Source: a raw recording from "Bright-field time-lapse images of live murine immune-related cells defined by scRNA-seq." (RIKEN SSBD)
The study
The depositors filmed single live mouse cells in bright field, then isolated each with an automated cell picker and assigned its type by single-cell RNA sequencing. One set covers three cell lines (T cell, leukemia, hematopoietic progenitor), the other primary blood mononuclear cells.

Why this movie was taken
It is one of many single-cell recordings pairing label-free images with a sequencing-based cell type, and was not chosen for any event. This cell was typed as the hematopoietic progenitor line; the three lines were apparently imaged as a mixture (inferred from the file name). Greyscale transmitted light, 20x objective, one focal plane; brightness is optical contrast and depends on focus, not a reporter. 30 frames, 1 min apart, 0 to 29 min. The field is a 32 x 32 µm crop, enlarged 4x to 0.08 µm per pixel, with fixed contrast. The crop appears re-centred on the cell in each frame (inferred), so travel cannot be read and neighbours may shift. Any other cell in view is of unknown type. No treatment is recorded; medium, temperature and substrate are unknown.

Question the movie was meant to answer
No specific question is recorded; one can ask what the shape, outline and optical texture of this cell look like over 29 min, and whether they change.

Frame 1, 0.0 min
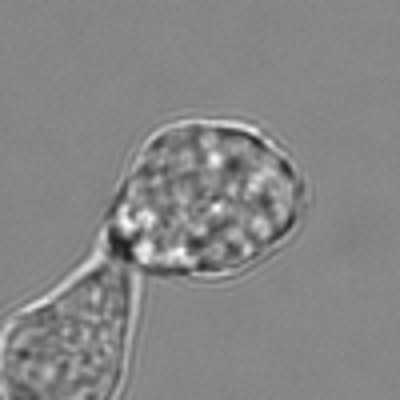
The subject is a single mouse hematopoietic progenitor-line cell, typed by sequencing after filming. Such cells grow largely unattached: an actomyosin cortex under the plasma membrane sets their shape, and a large nucleus fills much of a cytoplasm packed with mitochondria, vesicles and other organelles. In other blood cells, local changes in cortical tension or actin assembly produce blebs, protrusions or a trailing uropod within minutes, so one-minute sampling over 29 min can show whether this cortex is static or being remodelled. No stimulus is recorded, so the movie probes baseline behaviour.

The cell now looks intact, with a continuous, smooth, refractile edge and no blebs or swelling. It is about 15 by 12 µm and pear-shaped, narrowing toward a second cell of unknown type, which also tapers to the same point. Refractile granules, probably vesicles or lipid droplets, crowd the cytoplasm near this junction, while no nuclear border can be made out in this focal plane.

The paired tapering suggests that the cells are pulling on a shared attachment. They could be sisters late in cytokinesis, with the dense spot between them a midbody, or two cells adhering or overlapping at a narrow contact. One frame cannot decide; separation, persistence or widening of the neck would help.

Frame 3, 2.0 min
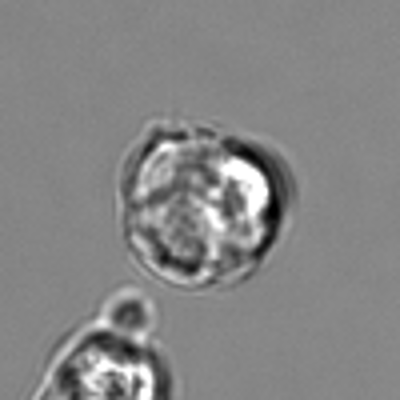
The progenitor rounds up before it parts from its neighbour, so its rounding is not simply recoil from a released pull; cortical tension has probably drawn it toward a sphere while the contact still held. Its length-to-width ratio falls from about 1.3 at 0 min to 1.1 at 1 min, when the neighbour's neck still meets it. At that moment the opposite flank pushes out a small pointed protrusion beside wrinkled membrane, probably local actin assembly or loose membrane over a contracting cortex. By 2 min that point has gone, the cell is a near-circle about 13 µm across, and a gap separates the pair, though an unresolved tether could remain.

The neighbour keeps a rounded knob, about 4 µm across including its halo, where its tip met the progenitor. This could be a retracting uropod-like process or a bleb. The abrupt loss of a fairly broad contact favours adhesion letting go over abscission, without excluding sisters.

Stronger contrast in both cells fits thickening as they round, but a focus change could contribute, so the internal compartments cannot be read as reorganised organelles.

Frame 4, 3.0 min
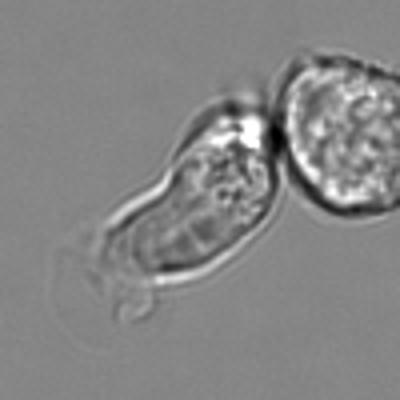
The centred cell is polarised, but it is probably not the one described at 2 min. The re-centring has likely moved to the former neighbour, with the 13 µm round cell beside it being the cell I called the progenitor. The side-by-side arrangement fits this, as does the size: the centred body, about 18 by 8 µm, looks too slender to hold the earlier sphere's volume unless it is very deep. Extreme reshaping within one minute remains possible, and which cell was sequenced is now uncertain.

The elongated cell has a front and a rear. A faint, thin sheet with a small curled fold reaches several micrometres beyond the end away from the contact, probably an actin-driven lamellipodium. Granules crowd the other half while the front half is smoother and may hold the nucleus, an order known in amoeboid leukocytes. Its rear lies against the round cell, so the pair either re-touched or merely abuts, and this contact could be holding the rear.

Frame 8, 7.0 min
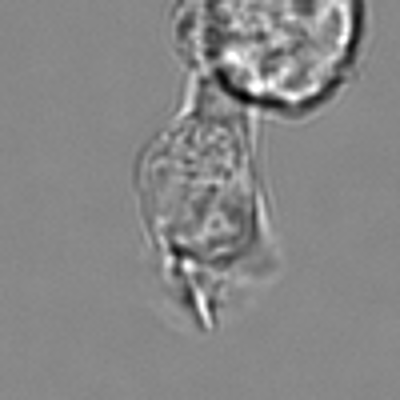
The elongated cell stretches, swings and flattens while its rear stays caught at the round cell, which fits the earlier idea that this contact holds it back. Its body bends at 4 min and is pinched at a waist by 5 min, with a rounded rear lobe still against its partner. Cortical contraction behind an extending front could squeeze it this way. Between 3 and 7 min the line joining the two cells turns by about 45° while their centres stay 13-14 µm apart, so the effort goes into turning around the partner and wins no distance from it.

By 6 min the cell is a low, extended strip with a ragged front. At 7 min its body has shortened to about 12 µm, leaving a thin, 4 µm-wide neck running to or beneath the round cell. A sheet-like veil with a sharp, 5 µm ridge extends from the front, probably lamellipodium buckled into a fold; a rigid spike is less likely. Its weak contrast suggests spreading on the substrate, though focus contributes.

The round cell carries a granular bulge 5-6 µm wide from 4 min, and a smaller lobe remains on the flank beside the neck at 6-7 min. In other cells a bleb typically expands in 10-30 s and retracts over 1-2 min (PMC4632591), so a lobe lasting about 3 min is more likely a cytoplasm-filled protrusion, unless successive blebs replaced one another.

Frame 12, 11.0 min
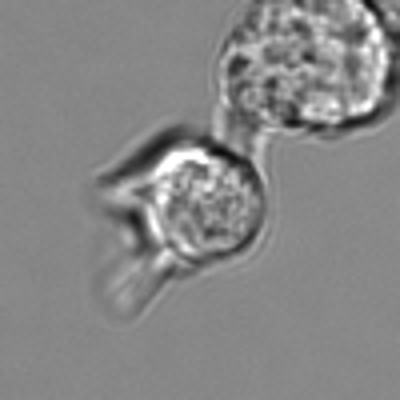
The elongated cell alternates between spreading and contracting without breaking free of its partner, probably because actin-driven extension at its front is repeatedly opposed by cortical contraction and a held rear. It shortens against the round cell at 8 min with only a ragged fringe in front, then stretches flat to about 19 µm by 9 min with a thick fold at the leading end. That extension is lost within a minute as the body draws up into a teardrop, and by 11 min it is a compact sphere about 9 µm across.

Rounding does not abolish protrusion: a thin spike about 4 µm long remains at 10 min, and at 11 min a pointed flap and a blunter one, blurred enough to be raised off the focal plane, emerge opposite the contact. The line between the cells turns roughly 30° one way by 9 min and about as far back by 11 min, so the cell rocks around its attachment and does not circle it steadily.

The neck reappears, 3-4 µm wide and nearly granule-free, too broad for a typical midbody bridge. The round cell's bulge is separated from the crawler by a dark boundary at 8 min and joins that cell's own outline at 9 min, so it is probably its own protrusion; only the pale fringe beside the neck at 10-11 min could be the crawler's rear lying beneath it.

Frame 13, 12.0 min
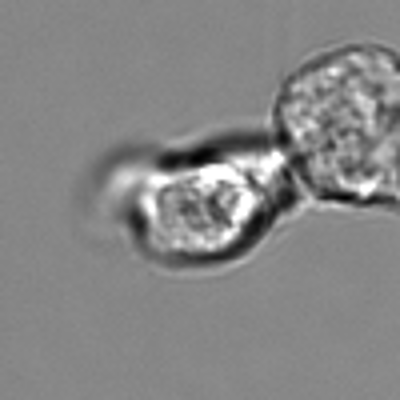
The crawler has swung about 30° around its attachment in one minute while the cells stay joined, which supports the pivot idea and shows the contact still holds. The distance between the two cell centres shortens from about 15 to 13-14 µm. The crawler's sphere has relaxed into an oval about 11 by 9 µm that tapers into the partner, so cortical rounding was again brief.

The rear has changed most. The pale, flat neck is now a thick, strongly refractile wedge 4-5 µm wide, probably because cortical contraction is gathering the spread tail and filling it with cytoplasm, though a focus shift could exaggerate the contrast; the closer spacing fits such shortening. A distinct boundary separates this wedge from the round cell, whose outline here is now smooth. The neck is therefore the crawler's tail, and so, probably, was the pale fringe that ran beside it.

In front, the two flaps of 11 min have given way to one blunt, blurred protrusion about 4 µm long, probably raised off the substrate. The front is still remodelling, but it gains no clear foothold.

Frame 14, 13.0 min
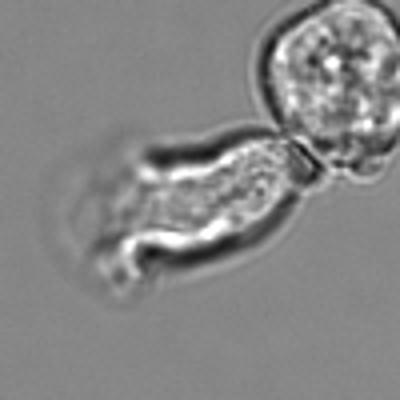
The crawler switches back from contraction to extension, probably because actin assembly at its front again outpaces cortical squeezing. In one minute the 11 by 9 µm oval becomes a body about 15 µm long with nearly parallel flanks. The blunt protrusion of 12 min gives way to a faint fan reaching several micrometres ahead, with a small curled fold at one corner. This fits a broad lamellipodium re-forming, but its low contrast cannot show whether it grips the substrate.

Polarity is restored too: granules gather in the rear half and the front half is smoother, the order seen at 3 min.

The rear still holds. The thick wedge has become a sharp-edged, granule-free tip 2-3 µm across, so its cytoplasm has probably moved back into the body while the attached tail stayed. Centre spacing stays at 13-14 µm while the line between the cells turns back by roughly 10°, so the strong swing of the previous minute has stopped and slightly reversed. A small scalloped lobe now shows at the round cell's lower margin beside this tip; it could be that cell's bleb or part of the crawler's tail.

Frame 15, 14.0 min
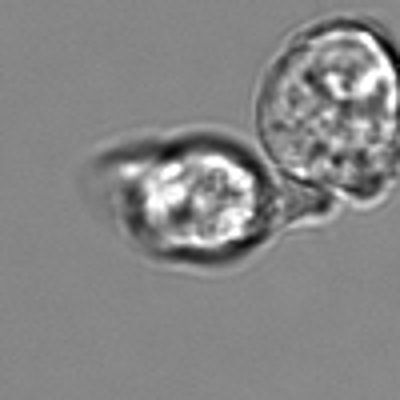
The crawler loses its extension again within a minute, probably because cortical contraction has overtaken actin assembly at the front. The 15 µm body becomes an oval about 11 by 10 µm, and the broad fan is reduced to one tapering flap about 4 µm long at a front corner. Its interior is again strongly refractile, consistent with thickening as it rounds, though focus may contribute, so the lost front-rear granule order need not mean that organelles have mixed.

The rear does not round up with the body. The 2-3 µm tip is now a tapering, nearly granule-free tail about 5 µm long, probably drawn out as the body gathers ahead of a held end. The tail runs along the round cell's lower edge, which stays distinct and is not visibly pulled outward, so its anchor could be the substrate beside or beneath that cell as well as the cell itself.

The scalloped lobe of 13 min is now broader and continuous with the round cell's outline, while a clear boundary separates it from the tail; it is therefore probably that cell's own protrusion.

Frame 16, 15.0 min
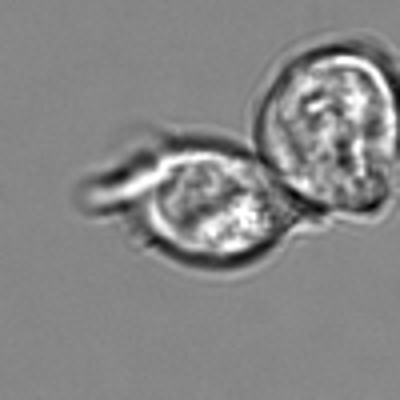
The crawler is now drawn against its partner instead of breaking away, probably because its held tail shortens by contraction and reels the body in. The 5 µm tail is reduced to a short stub, centre spacing falls from about 13 to 11 µm, and the rear flank lies along the round cell across a dark, distinct boundary. The angle between the cells hardly changes, so this is approach rather than pivoting. Re-centring hides which cell moved, and the partner shifting over the tail would look similar.

The front remains active: its tapering flap is now a thick, refractile ridge about 6 µm long, probably a lamellipodium rolled or folded on itself with little grip. Granules again lie mainly toward the rear, leaving a rounded, smoother region in front that may hold the nucleus. The recovered order supports the view that organelles had not mixed.

The round cell's lower lobe has widened and contains granules, favouring a cytoplasm-filled protrusion over a clear bleb.

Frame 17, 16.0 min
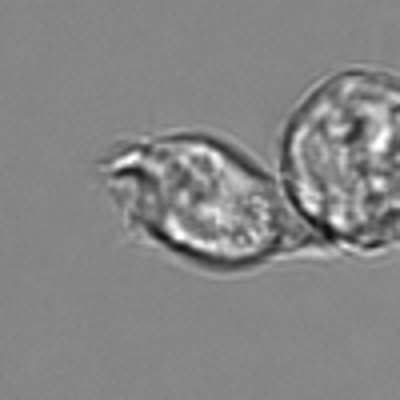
The crawler gives back most of the approach it made a minute ago: centre spacing widens from about 11 to 12 µm, yet the rear stays in contact. Its contracted tail has probably been stretched again, by the front pulling or by the partner moving. The short stub is now a thin, granule-poor wedge about 4-5 µm long that fans along the round cell's flank. The reeling-in I proposed at 15 min was therefore brief, and the contact survives both shortening and stretching. The line between the cells also turns by nearly 20°, so pivoting resumes.

The thick front ridge shrinks to a hooked fold 3-4 µm long, with a faint, ragged veil beside it. This suggests a partly unrolled or retracting lamellipodium with little grip. Granules remain toward the rear, so polarity persists.

The round cell looks broader and more circular, probably by rounding or rotating; its lower lobe now lies partly outside the view, so its fate is uncertain.

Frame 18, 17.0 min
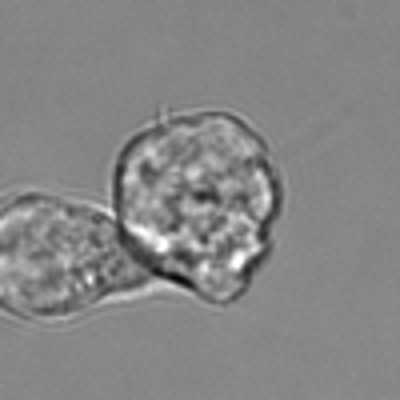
The round cell is now the centred one, because the re-centring has switched cells again; this supports the swap inferred at 3 min and leaves the identity of the sequenced cell open. The pair itself has hardly rearranged: the crawler's granule-rich rear keeps its place beside the partner and its tail still fans along that cell's flank, so the attachment holds. The crawler's weaker contrast fits renewed flattening, but focus may contribute, and its front is out of view.

The round cell's lower lobe, lost from view at 16 min, persists as a blunt, partly granular protrusion about 4 µm wide. It projects slightly further than the margin seen then, and the membrane beside it is notched and folded. Local cortical contraction squeezing cytoplasm into a weaker region could produce this, as could slower actin-supported protrusion; several minutes' persistence argues against a brief bleb. A spike about 1 µm long on the opposite margin may be a filopodium or membrane fold. This cell is therefore also remodelling its cortex while staying broadly round.

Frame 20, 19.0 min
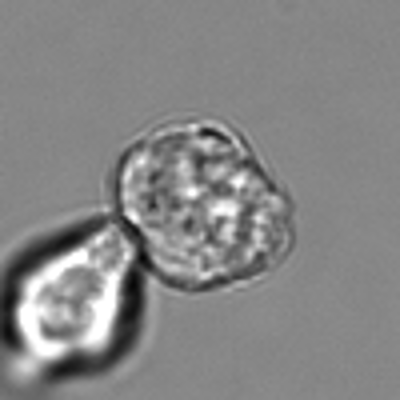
The crawler abruptly draws up and probably lifts most of its body off the substrate, while its tail stays held at the round cell. At 18 min it is still low and weakly contrasted; by 19 min it is a thick teardrop with a broad, blurred, refractile rim. Its granular tip and the round cell stay sharp with little added contrast, so a whole-field focus shift cannot explain this. Cortical contraction after loss of front adhesion would do so. A blurred knob at the free end may be its collapsed front. The body also swings about 20° around the attachment.

The contact narrows first, from about 7 to 5 µm by 18 min, then to about 4 µm, as the fanned tail is gathered in, yet it holds.

The round cell elongates to about 15 by 12 µm at 18 min as its lower lobe broadens, then absorbs that lobe. A thin, scalloped margin appears on the side away from the crawler, probably a new protrusion, although cell rotation could carry the old lobe there. The spike has gone.

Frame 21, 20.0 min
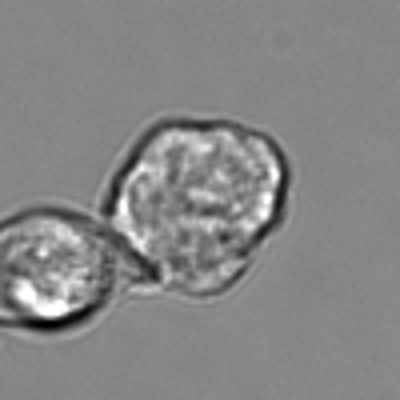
The crawler's lifted, contracted state is brief: within a minute its body comes back into focus as an oval about 9 µm across, probably settling toward the substrate as cortical tension eases. The broad, blurred rim gives way to a sharper edge and visible granules, though one flank stays strongly refractile and therefore probably thick. Its front is out of view, so whether new adhesion pulled it down is unknown.

The tail spreads again as the body relaxes. The granular tip becomes a pale, nearly granule-free wedge about 4 µm long, and its contact with the round cell widens from about 4 to 6-7 µm, so the narrowing at 19 min was not the start of detachment. The body also swings roughly 15° about this hold.

The round cell's thin, scalloped margin is replaced by a smoother, darker edge, while a thin-rimmed lobe about 5 µm wide now bulges beside the tail tip. Retraction with new protrusion, or rotation carrying one lobe around, would both fit.

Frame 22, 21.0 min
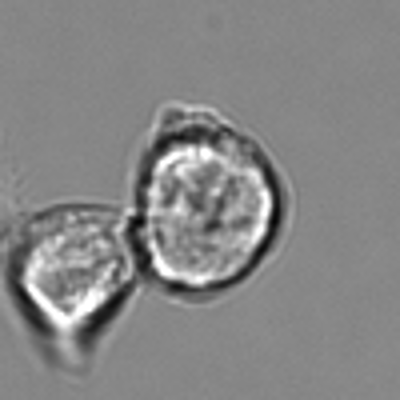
The crawler is drawn in against its partner again, probably because its held tail has shortened by contraction. The pale wedge of 20 min is gone, and the body, about 9-10 µm across, abuts the round cell along a sharp, scalloped boundary about 5 µm long. Centre spacing falls from roughly 13 to 11-12 µm with little change in angle, much like the brief approach at 15 min.

The crawler's shape has also turned: its thick, refractile edges converge on a blurred taper about 4 µm long, pointing sideways to the contact. This is probably a protrusion or contracted fold raised off the focal plane. Faint streaks beyond the side away from the partner may be a thin remnant of the front.

The round cell contracts from about 14-15 to 11-13 µm across, with a thicker rim fitting a taller body. Its lobe beside the tail is absorbed, while a thin, ruffled cap about 5 µm wide appears nearly opposite. Retraction with new protrusion therefore seems likelier than rotation, which would need about half a turn in a minute.

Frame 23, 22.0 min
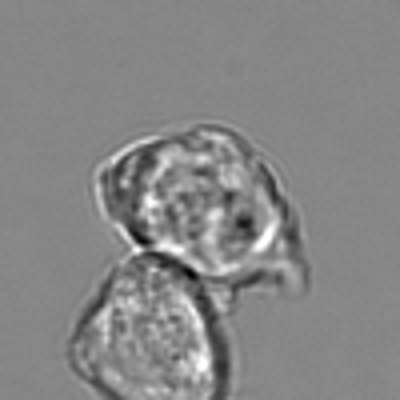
The round cell loosens and spreads, probably because cortical tension drops and actin-supported protrusions push out from several margins. Its thick refractile rim gives way to thinner edges as the body broadens from 11-13 to about 15 µm. A blunt lobe about 3-4 µm wide bulges on one side and a thin sheet with a pointed corner opens on the other, so this is outgrowth in more than one direction. A dark spot about 1 µm across appears inside; it may be a vacuole or dense granule coming into focus.

The crawler swings about 45° around the contact with centre spacing near 11 µm, its largest pivot yet. It is now a finely granular pear at least 12 µm across, narrowing toward a 5-6 µm contact, consistent with relaxation and flattening. The attachment therefore survives both cells changing shape together. Exchanged identities are possible but would require roughly a 130° swing. A small pale tag beside the junction could belong to either cell.

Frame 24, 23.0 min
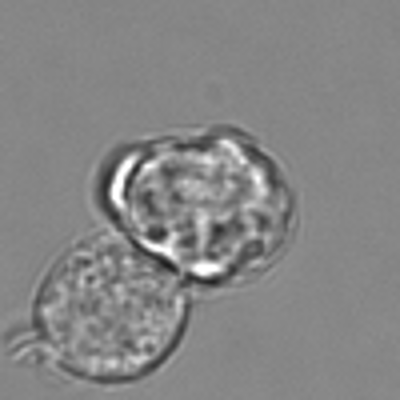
The round cell tightens again, so its loosening at 22 min was brief; cortical contraction has probably overtaken protrusion. The pointed sheet is drawn in to a thin, layered rim, and the blunt lobe on the opposite side gives way to a smooth flank with a thick refractile crescent. The body stays about 15 by 12 µm, so the extra contrast suggests local thickening more than shrinkage. Several dark patches separated by pale bands replace the single dark spot, which makes one lasting vacuole less likely; surface folds or a focal change could produce this.

The crawler does the opposite: its pear becomes an evenly granular disc about 12 µm across with thinner, weaker edges, consistent with relaxation and flattening. A curled fold about 4 µm long lies opposite the contact, as at 3 and 13 min, supporting its identity and a front pointing away from its partner. The contact remains about 6 µm wide while the crawler swings roughly 20° around it, so flattening does not free it.

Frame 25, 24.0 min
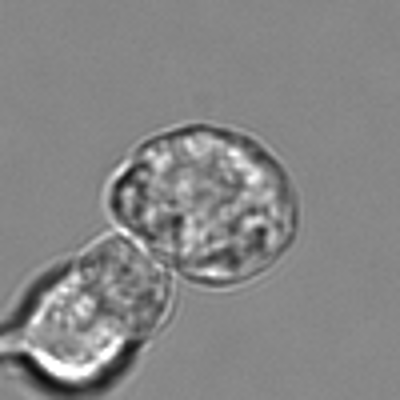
The crawler ends its relaxed, flattened phase by contracting most strongly at its free half, while the half beside its partner stays low. The 12 µm disc becomes a body about 13 µm long and 9 µm wide. Its free half gains thick, refractile edges, but the contact half remains granular and thin-edged. This difference within one cell argues against a focus shift alone; the free end has probably thickened or lifted, as at 19 min.

Where the curled fold lay, a narrow process 1-2 µm wide now runs out of view. It could be the collapsed front drawn out from a remaining foothold, or a new protrusion. The contact stays about 6 µm wide with little pivoting, so the attachment survives this contraction too.

The round cell smooths: its ruffled rim and thick crescent give way to a thin, even outline while it stays about 15 by 13 µm. Its cortical tension is probably more evenly distributed, although a changed height or focus may contribute to the lower edge contrast.

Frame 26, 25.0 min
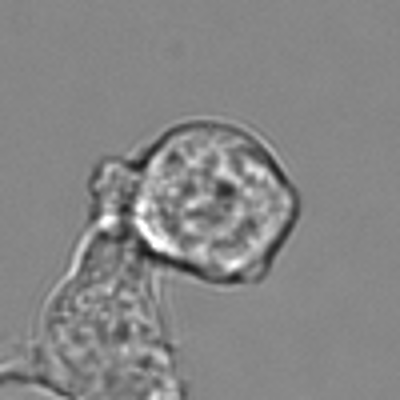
The crawler reverses its contraction and stretches out, probably because cortical tension at its free half has eased while the front pulls or spreads again. The thick, refractile edges of 24 min are gone, and a thin-edged, granular wedge at least 14 µm long widens from a 3-4 µm neck to about 10 µm before leaving the view. The low, contact-side half of 24 min narrows into a granule-poor neck, so its cytoplasm has probably moved forward. The body axis swings about 40°, yet the neck still meets the round cell. A pale, curved edge beside the wider end could be a folded front or another cell.

The round cell contracts from about 15 by 13 to 13 µm across and regains a thick, refractile rim; the crawler's simultaneous thinning argues against a focus shift alone. A knobbly lobe 3-4 µm wide appears at the junction, perhaps cytoplasm squeezed from this cell or the crawler's tail end; dark constrictions on both sides leave its owner unclear. A smaller, thin-rimmed bulge on another margin is more clearly the round cell's own.

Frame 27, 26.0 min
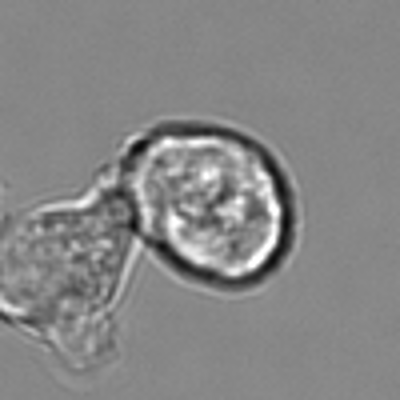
The round cell completes the rounding begun at 25 min, probably because cortical contraction now acts around most of its margin. The corner and small thin-rimmed bulge are absorbed into a smooth outline about 13 µm across. Its refractile rim thickens while the crawler stays thin and sharp-edged, so a taller or lifted body is likelier than a whole-field focus shift. The rim is thinnest beside the crawler, suggesting that the attachment holds this flank lower.

The knobbly junction lobe collapses to a beaded fringe about 1-2 µm wide. It could have been resorbed by the round cell or drawn out with the crawler's tail, so its owner remains unresolved.

The crawler stays flat and swings very roughly 40° about a neck still 3-4 µm wide. It pushes out a granular lobe about 5 µm wide, edged by a faint sheet, probably a lamellipodium forming at a new site. A straight, bright edge about 5 µm long joins neck and lobe, consistent with membrane under tension between two holds. Granules extend closer to the neck, so cytoplasm may have flowed back.

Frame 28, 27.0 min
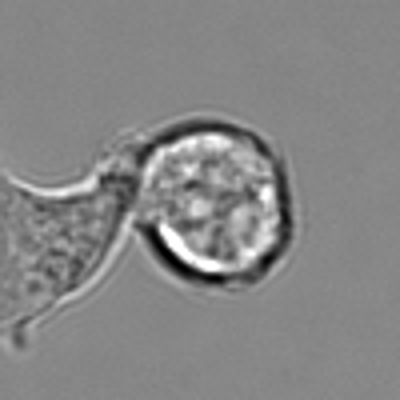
The crawler pulls its flat body taut between the round cell and footholds probably beyond the view. The granular lobe and faint sheet of 26 min are gone, so that new front was short-lived. A thin wedge now widens from a 3-4 µm neck to about 12 µm, with both flanks curving inward. In other adherent cells such concave edges form where contractile cortex is strung between discrete attachments. A dark knob 1-2 µm across at the outer corner could be one of these holds or the collapsed lobe's remnant.

The round cell stays contracted at about 12-13 µm, but its far margin becomes slightly angular, so the rounding I called complete was still uneven. At the junction its rim fades over 2-3 µm beside a thick refractile crescent, consistent with local flattening or overlap by the crawler; this is not evidence of fusion. The beaded fringe spreads into a paler, frilly flap still of unclear ownership. The attachment holds under this apparent tension.

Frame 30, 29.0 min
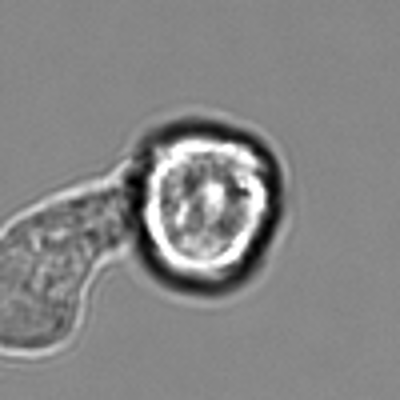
The crawler lets go of its taut, strung-out shape, probably because a hold or protrusion at its front is released and cortical tension redraws the body. The knob at its outer corner is replaced by a rounded margin by 28 min, while a faint, ruffled veil still spreads from the opposite flank. By 29 min that veil is gone and the concave flank has become gently convex, leaving a blunt, granular tongue. Its contact broadens from 3-4 to about 6-7 µm, so the released tension does not lead to separation.

The round cell thickens or lifts without clearly narrowing. At 28 min its outline is angular and a knob 2-3 µm wide protrudes away from the contact, perhaps a small bleb; by 29 min both have smoothed away. Its diameter stays at about 12-13 µm, but its refractile rim broadens and deepens while the crawler remains sharp, so a taller or raised body is likelier than further shrinkage of the footprint. Its rim now closes across the junction, further evidence against fusion, and the frilly flap has gone.

The movie ends with the pair attached and the sequenced cell's identity unresolved.

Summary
Two touching cells appear to remodel continuously through competition between cortical contraction, which rounds and thickens them, and protrusion, probably actin-driven, which spreads them. At 0 min they taper to a shared contact. The centred cell rounds by 1 min with the contact still holding, and at 2 min a gap appears. By 3 min contact is back, or the cells merely abut, and they remain together to 29 min.

The more motile cell, the crawler, repeatedly extends and rounds: it is stretched at 9 min, compact at 11-12 min, extended at 13 min and rounded at 14 min. It lifts or thickens at 19 min, flattens to a disc at 23 min, is taut at 27 min and relaxes by 29 min. It swings back and forth around the contact by tens of degrees, mostly with 11-15 µm between cell centres, and its rear tail shortens and re-stretches (15-16 min).

The round cell changes less in outline. It carries lobes (4-7 and 17 min), loosens (22 min), and tightens to about 12-13 µm by 25 min. After that its footprint hardly changes while its rim thickens to 29 min. Molecular activity was not imaged, so the actomyosin mechanism is inferred from shape and speed.

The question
Partly answered. Shape, outline and texture all change, often within a minute, and neither cell is static. The centred cell is pear-shaped with a thin, smooth edge at 0 min, a strongly refractile oval at 12 min, lobed at 17 min, broad with an uneven rim at 23 min, and round with a thick rim at 29 min.

These frames do not follow one cell: centring probably passes to the crawler by 3 min and back by 17 min. Which cell was sequenced as the progenitor is therefore uncertain. In companion recordings with the same plate number, a progenitor-typed cell is mostly compact and coarsely mottled, like the round cell here, while a leukemia-typed recording shows a pair throwing out folded fronts much as the crawler does. One recording of each, with neighbours of unknown type, is only a hint that the round cell is the progenitor. Texture is also only partly readable, because height and focus alter granule contrast and no nuclear border was resolved.

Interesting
1. The contact survives repeated contraction, stretching and swinging (3-29 min), although a gap appeared at 2 min. The pair in the leukemia-typed companion recording also stays joined for all 30 frames, so lasting contact is not peculiar to these two cells. It could be adhesion, a shared substrate hold or a late division bridge. Persistence is fairly certain; its nature is not. Imaging membrane, tubulin and midbody markers, with integrin blocking, would separate these.

2. The crawler's fronts form and collapse within minutes (9-10, 13-14, 26-27 min), perhaps because they grip poorly while the rear is held. Confidence in the turnover is high, in the cause low. LifeAct with interference reflection microscopy, on substrates of differing adhesiveness, would test it.

3. The round cell tightens at 24-25 min and then thickens or lifts (26-29 min) at nearly constant diameter while its neighbour stays thin and sharp, which argues against a whole-field focus shift. This could be a passing contraction, detachment or mitotic rounding; confidence is moderate for thickening, low for cause. Z-stacks, a DNA dye, longer filming and myosin inhibition would distinguish them.

